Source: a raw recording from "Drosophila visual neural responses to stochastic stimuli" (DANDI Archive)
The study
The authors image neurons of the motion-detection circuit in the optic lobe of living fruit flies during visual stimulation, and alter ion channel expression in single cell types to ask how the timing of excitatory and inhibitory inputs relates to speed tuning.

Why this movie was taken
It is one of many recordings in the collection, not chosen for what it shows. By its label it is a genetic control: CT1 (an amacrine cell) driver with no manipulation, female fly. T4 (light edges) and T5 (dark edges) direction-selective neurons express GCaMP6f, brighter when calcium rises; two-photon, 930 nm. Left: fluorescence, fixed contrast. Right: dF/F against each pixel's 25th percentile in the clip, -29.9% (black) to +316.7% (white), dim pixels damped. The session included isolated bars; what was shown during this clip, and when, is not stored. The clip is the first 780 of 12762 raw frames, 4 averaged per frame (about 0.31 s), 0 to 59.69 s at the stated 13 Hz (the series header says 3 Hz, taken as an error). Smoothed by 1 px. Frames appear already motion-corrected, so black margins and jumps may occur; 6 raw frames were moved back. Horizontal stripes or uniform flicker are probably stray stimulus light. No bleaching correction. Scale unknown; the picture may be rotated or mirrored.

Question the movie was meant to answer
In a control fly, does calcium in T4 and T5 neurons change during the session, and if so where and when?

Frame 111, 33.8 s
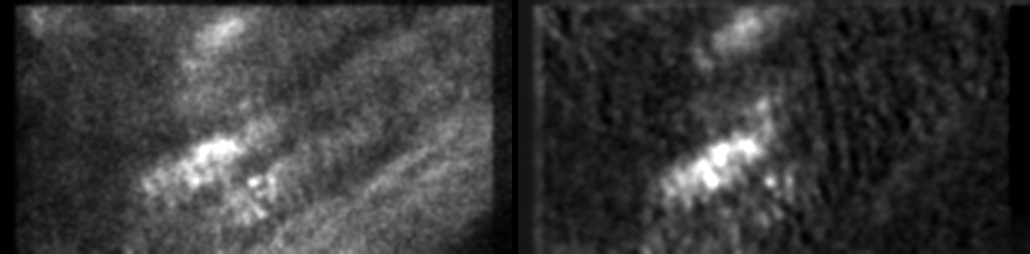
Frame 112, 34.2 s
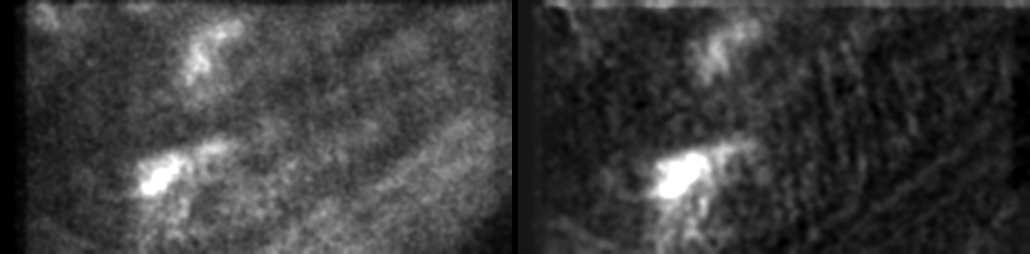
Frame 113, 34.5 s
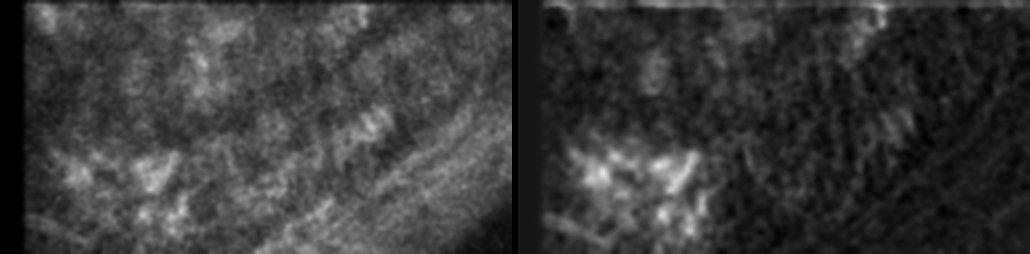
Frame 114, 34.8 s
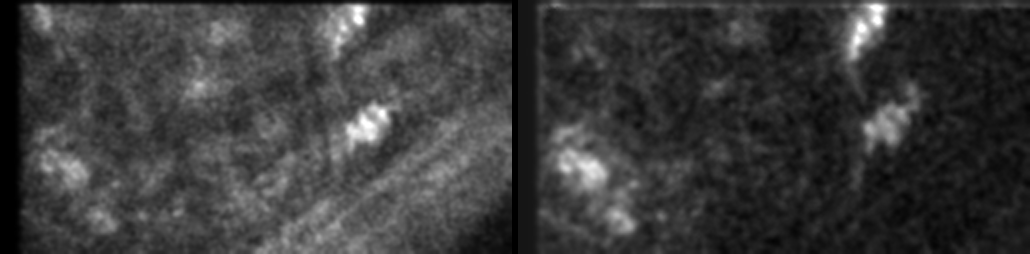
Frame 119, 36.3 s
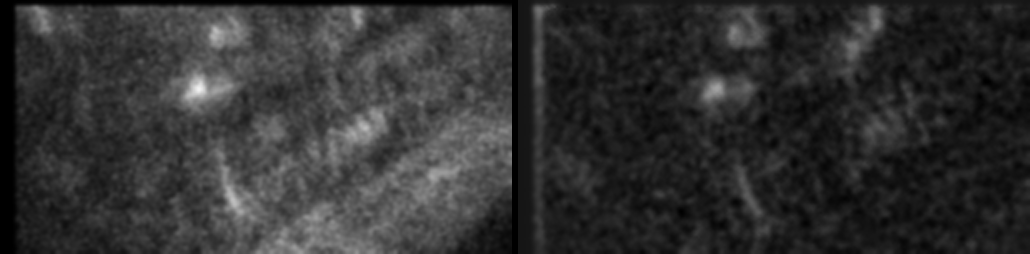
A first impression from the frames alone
A prolonged, stationary multi-cell episode is missing when the travelling sequence repeats. Seen: the sequence beginning at 32.6 s is followed by a pair of arbors that stay bright in place for about 1 s, then by a central spot and neurites active for several seconds. The same travelling pattern returns about 12.3 s later (33.5 s pattern at 45.8 s), but no matching pair or sustained spot appears at about 47-53 s. Inference: this episode is not a fixed consequence of the same edge passing. It could be a different stimulus event, a response to only one contrast polarity, or a change in the fly's state. Image displacement is large from 33.5 to 36.0 s, so the fly may have moved; octopamine released during locomotion is known to alter motion-pathway activity. The sustained activity may be an internally gated response.

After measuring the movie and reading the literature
Motion cells linger after one sweep, not another
A few motion-detecting cells stayed active in place for seconds after one visual sweep but not after a similar one 12 seconds later; the same imbalance appears in five of six flies, so the two sweeps were probably different stimuli (perhaps a light and a dark edge), although why those particular cells linger was not tested.

What decides the cause could not be tested: the stimulus log is not stored, behaviour was not recorded, and each fly offers only one such pair of sweeps in 60 s.

The episode itself is real. After a wave of activity crossed the field at 32.6-34.8 s, two arbors behind it lit up and stayed in place for over a second, at about twenty times their usual level. A spot and two neurites then remained bright until about 40 s. A wave in the same direction crossed at 44.6-46.8 s, and the pair and spot stayed at or below 13% afterwards. The contrast is not perfect: the spot had fired strongly at 27 s, and the left neurite fires with both waves. Averaging, smoothing and the baseline treat both windows alike and cannot create it.

Other flies show that much of this is the stimulus. All six movies, of three genotypes, respond at the same times, and the 34 and 46 s waves run in the same direction in six of six. The background rises after the 12 and 34 s sweeps and falls after the 25 and 46 s sweeps, in every image tile in four of six movies, but only 76 of 96 tiles here and 67 of 96 in another. I infer a light edge followed by a dark edge. Part of the step may be neural, because in two movies it scales with local brightness. Lingering activity exceeds that after the 46 s wave in five of six flies, whatever the threshold and window. The sweeps are therefore probably not the same stimulus, as the first reader suspected.

Polarity does not explain which cells linger. On the same reading the 12 s sweep is a light edge too, yet the main fly shows nothing after it, and the 12 against 25 s comparison holds in only two to four of six flies. Control T4 and T5 cells in a published study hardly respond to full-field flashes.

The movement and octopamine idea is not supported, but not excluded. Larger jumps at 52 s were followed by silence, and two flies linger with almost no residual motion. Against me, residual motion was higher around 34 s than 46 s in three flies, this one included, and registration hides true motion.

A second local stimulus, trial variability, and small retinal movements over a static scene (PMC10103069) remain open. The source paper could not be read and may state the stimulus order. What is left as new is small: a few cells lingering for seconds, cause unknown.

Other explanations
1. Fly movement or octopamine gating (first reader). For: frames 111-112 are among the largest jumps, and in the main movie residual motion was 1.82 px at 32.5-36 s against 0.31 at 44.8-48.3 s; other5 and other6 also moved more around 34 s (3.15 against 1.96; 1.33 against 0.74). Activity has a weak same-time link to the focus index (rho 0.25). Against: the jumps at frames 170-171 were followed by 0.00% pixels above +100%; later activity is unrelated to motion (rho -0.09 to 0.14, lags 0-8 frames); other2 and other3 show the lingering surplus with residual motion of 0.27 px or less. Stored frames are already registered, so true motion is only partly measurable. About 0.15 as the main cause.
2. Small retinal movements over a static lit scene. For: retinal saccades occur with stationary scenes and activate visual neurons (PMC10103069). Against: no eye tracking, untested. About 0.15 as a contributor.
3. An additional local stimulus at about 34.5-40 s. For: bumps near 37-39 s in main, other2, other5 and weaker in other6, and the surplus in 5 of 6 at this time but not after the 12 s sweep. Against: other4 lacks it and the cells are scattered. About 0.3 as a contributor.
4. Ordinary trial variability or spontaneous firing. For: the spot and neurites fire at other times, and n=1 per fly. Against: the imbalance has the same sign in 5 of 6. About 0.25 as a contributor.
5. Registration or focus artefact. Against: compact arbors up to about 20 times their median, similar focus. Under 0.05.

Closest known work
Nearest: PMC10103069 (opened at passages): small retinal saccades during stationary viewing, and retinal movements shift receptive fields and activate visual neurons. Same: visual activity without a moving stimulus. Differs: LC14 recordings in the passages read, not T4/T5 calcium. Left as new, if anything: individual T4/T5 cells lingering for seconds after one sweep type; the cause is untested.
PMC13211874 (opened): ON and OFF edges open T4/T5 recordings in that laboratory; control T4/T5 hardly respond to full-field flashes, while Mi1 holds a plateau in light. Same: edge stimuli. Differs: averages; the weak flash responses count against a simple light response.
PMC8371135 (opened): sustained Tm9 responses, receptive field sharpened by an octopamine agonist. Differs: no lingering T4/T5 episodes in the passages read.
PMC4443275 (opened): octopamine agonist alters H1 tuning in adapted blowfly. Differs: species, neuron, no stationary episode.
PMC9651947 (opened): shared trial gain, weakly negatively correlated with walking. Differs: optic glomeruli, opposite sign.
PMC10168698 (abstract only): walk-related brain activity.

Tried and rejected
Same stimulus repeated in a changed fly: disfavoured by the timetable shared by 6 of 6 movies and the lingering surplus in 5 of 6. Strict polarity rule for lingering: rejected, since the 12 s against 25 s pair gives 2-4 of 6 and reverses in the main movie. Motion trigger: not supported by lagged correlations or by frames 170-171, but not excluded, as motion was higher near 34 s in main, other5 and other6. Stray light as the sole source of the background step: fits other4 and other6, not other2 and other5. Focus or registration artefact: rejected. T4/T5 assignment by layer: not attempted.

